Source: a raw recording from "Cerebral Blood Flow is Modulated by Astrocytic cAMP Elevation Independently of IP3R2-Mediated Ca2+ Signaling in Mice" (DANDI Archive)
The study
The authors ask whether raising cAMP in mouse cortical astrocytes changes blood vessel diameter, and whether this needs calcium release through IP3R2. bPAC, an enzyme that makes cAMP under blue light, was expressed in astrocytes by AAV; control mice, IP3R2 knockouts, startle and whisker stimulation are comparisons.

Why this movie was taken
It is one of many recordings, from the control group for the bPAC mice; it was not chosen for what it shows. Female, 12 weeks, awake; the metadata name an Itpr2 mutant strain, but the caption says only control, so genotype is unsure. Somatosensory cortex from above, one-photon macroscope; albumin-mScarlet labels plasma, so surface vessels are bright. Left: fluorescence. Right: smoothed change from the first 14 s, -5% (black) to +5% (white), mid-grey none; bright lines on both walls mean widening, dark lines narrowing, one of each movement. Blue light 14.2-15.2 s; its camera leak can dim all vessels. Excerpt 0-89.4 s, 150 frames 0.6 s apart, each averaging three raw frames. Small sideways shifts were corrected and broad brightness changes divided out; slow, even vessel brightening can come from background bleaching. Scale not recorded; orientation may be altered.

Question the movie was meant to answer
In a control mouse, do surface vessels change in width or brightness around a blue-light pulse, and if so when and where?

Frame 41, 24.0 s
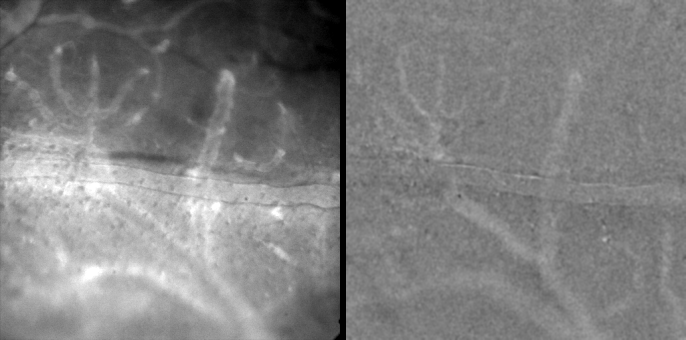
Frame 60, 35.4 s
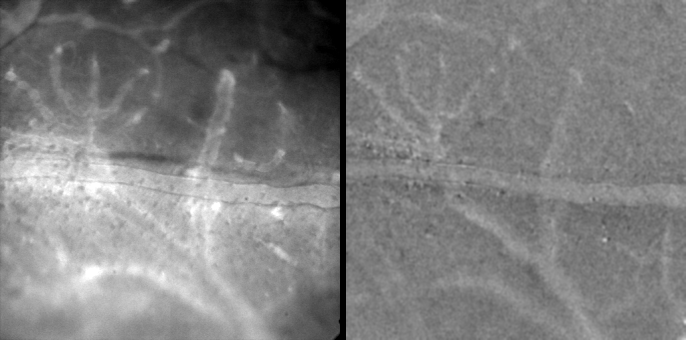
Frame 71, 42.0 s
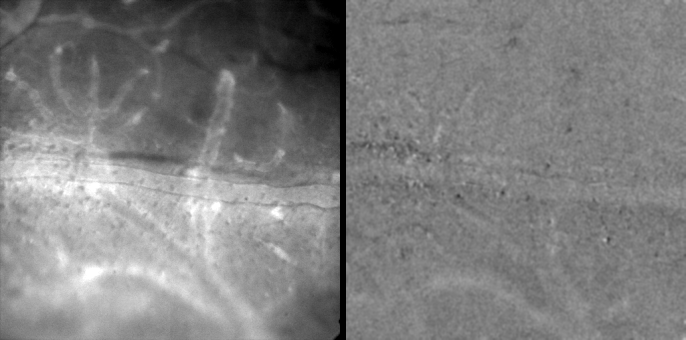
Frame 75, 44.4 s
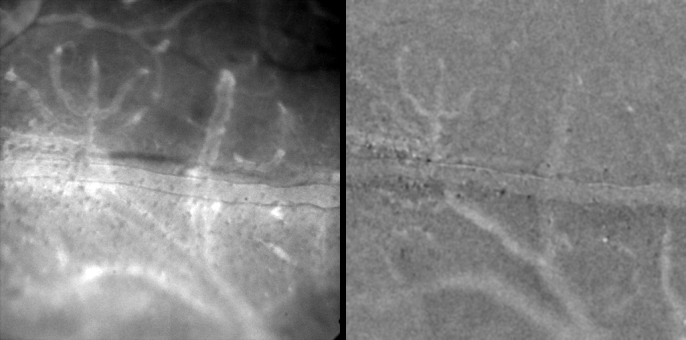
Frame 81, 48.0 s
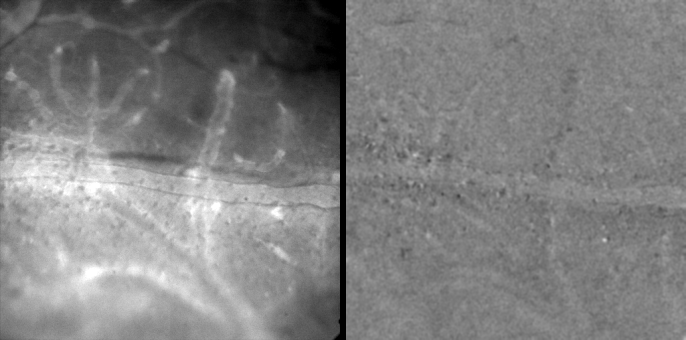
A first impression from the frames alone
Thin peripheral vessels repeatedly brighten in the gaps, one or two frames before the large tree. Seen: the arcade and thin vessel are bright at 23.4, 37.8, 43.8, 65.4, 73.8 and 82.2 s, and the tree rises within about 0.6-1.2 s. They are weak at most tree peaks. The repeated order is hard to get from one global brightness or focus change. Established: vasomotion passes from arteries to veins, but the cited delay is about 0.3 s. Inference: the thin vessels may be arterial and the tree venous, with arterial tone changing the blood content of the veins. The near-alternation could instead be a sign difference, if plasma brightens thin vessels while absorbing blood darkens thick ones. Vessel type and flow direction were not seen.

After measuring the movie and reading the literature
A vessel widens, then other vessels brighten
In one field of one awake control mouse, spontaneous slight widening of one set of surface vessels was followed about 0.7 seconds later by brightening of another, vein-like set, but five other movies did not show this clearly and tissue movement may contribute.

Two things speak against a wide claim and come first. No other movie shows the sequence clearly: pixels with a distinct 0.6 s lag fill 5.44% of this field and at most 0.08% of five others, including 0.00% in the same mouse's other field. And tissue motion accounts for much of it statistically. Speckle displacement shares 32-50% of the tree's variance, and nine motion and focus regressors reduce the lagged correlations to -0.06 to 0.25, where scrambled ones leave 0.41-0.66.

Within this recording the order is real. After the arcade's 17 peaks, the tree vessels were brighter in the next frame 14-16 times, more than scrambled traces give. Correlation is near zero in the same frame and 0.49-0.76 one frame later, the interpolated lag is 0.67-0.91 s, and it was there before the light. It is not a rule for every event; the oblique vessel fails at three peaks.

The leaders include real widening. The band's width follows arcade brightness in the same frame in all five segments, and in four the walls move apart; in the fifth only the lower wall moves. This survives motion regression at 0.69-0.82. It suggests an arterial network, but flow direction and smooth muscle were not seen.

The followers are less clear. The oblique, trunk and lower vessels are dark in the average image, and brighten centrally. Reduced absorption, through oxygenation, haematocrit or calibre, fits, but no cause was tested. Vessel swelling can move tissue, and moving tissue can change brightness, so the motion result does not decide which causes which. The first reader's arterial-to-venous idea is partly supported; the pure sign-difference idea does not explain the positive delayed peak.

Processing: averaging three raw frames is the same for every pixel and cannot by itself delay one vessel against another, but it limits lag to one frame plus interpolation and may alias breathing or heartbeat. Broad division can create dark flanks and negative tissue values, not a vessel-specific delay. Shift correction left residual motion, the main doubt. The 89 s excerpt limits the count to 17 peaks.

Passage of vasomotion from arterial walls to veins is known in awake mice, 0.33 +/- 0.58 s; the same label has shown arteriole dynamics. The source paper could not be found, and the record is silent. This is one more example of a known kind, in one field of one mouse.

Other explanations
1. Tissue motion or multi-axis focus change: about 0.3. For: left-side speckle displacement dy alone shares 32-50% of tree variance; with three speckle regressors the arcade-tree r at +0.6 s falls from 0.65, 0.66, 0.75, 0.48, 0.47 to 0.38, 0.39, 0.48, 0.16, 0.12 (scrambled regressors leave 0.63, 0.64, 0.72, 0.47, 0.45); nine regressors leave 0.05, -0.02, 0.25, 0.11, -0.06 (scrambled 0.58, 0.59, 0.66, 0.43, 0.41). Upper-field focus score correlates -0.52 with the arcade at +1 and -0.64 with oblique at 0. Against: arcade-width r survives (0.82 with three, 0.69 with nine), opposed wall motion is not translation, speckle focus shares 0-1% of tree variance, profiles are central humps. Swelling vessels can move tissue, so regression cannot decide direction of cause.
2. One static focus variable: unlikely, because of forward/backward asymmetry 0.68-1.10.
3. Global brightness: unlikely; near-zero same-frame correlation, avascular patches differ.
4. Sign difference only: would give a negative same-frame peak; observed -0.08 to 0.10 for arcade top. Absorption may still set the tree's sign.
5. Aliased breathing or heartbeat: about 0.1, untested without faster raw data.

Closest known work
Nearest: PMC12361817 (passages opened), awake mouse laser speckle, arterial-wall vasomotion reaching veins after 0.33 +/- 0.58 s. Same order; differs in signal (flow amplitude against plasma brightness) and lag (0.67-0.91 s here, inside their spread). What is left as new: only this instance in plasma fluorescence, with vessel width as the leader and filling of dark vein-like vessels as the follower. PMC10487464 (passages opened): same label and thinned-skull macroscope, spontaneous arteriole diameter dynamics; no vein lag in passages seen. PMC11931294 (passages opened): artery, vein and meningeal-vein haemoglobin at locomotion, early vein decrease then rise; intrinsic imaging, not spontaneous arterial peaks. PMC11023696 (passages opened): TexasRed vasomotion through skull, nearly synchronous across regions.

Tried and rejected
Against or unhelpful: motion and focus regression; ROI traces in the other movies, mostly no lag; lag maps by eye (other3 inconclusive); scaling fits, which gave negative or mixed signs for vein dilation and amplitude because vessels with dark centres break the fit. The hand-picked other4 tributary is withdrawn as a repeat after the ROI-free test. Oblique-to-width lags are weaker than arcade-to-tree: width to oblique 0.34-0.47 at +0.6 s. Not possible here: raw 5 Hz traces, flow direction, smooth-muscle label, two-wavelength imaging.

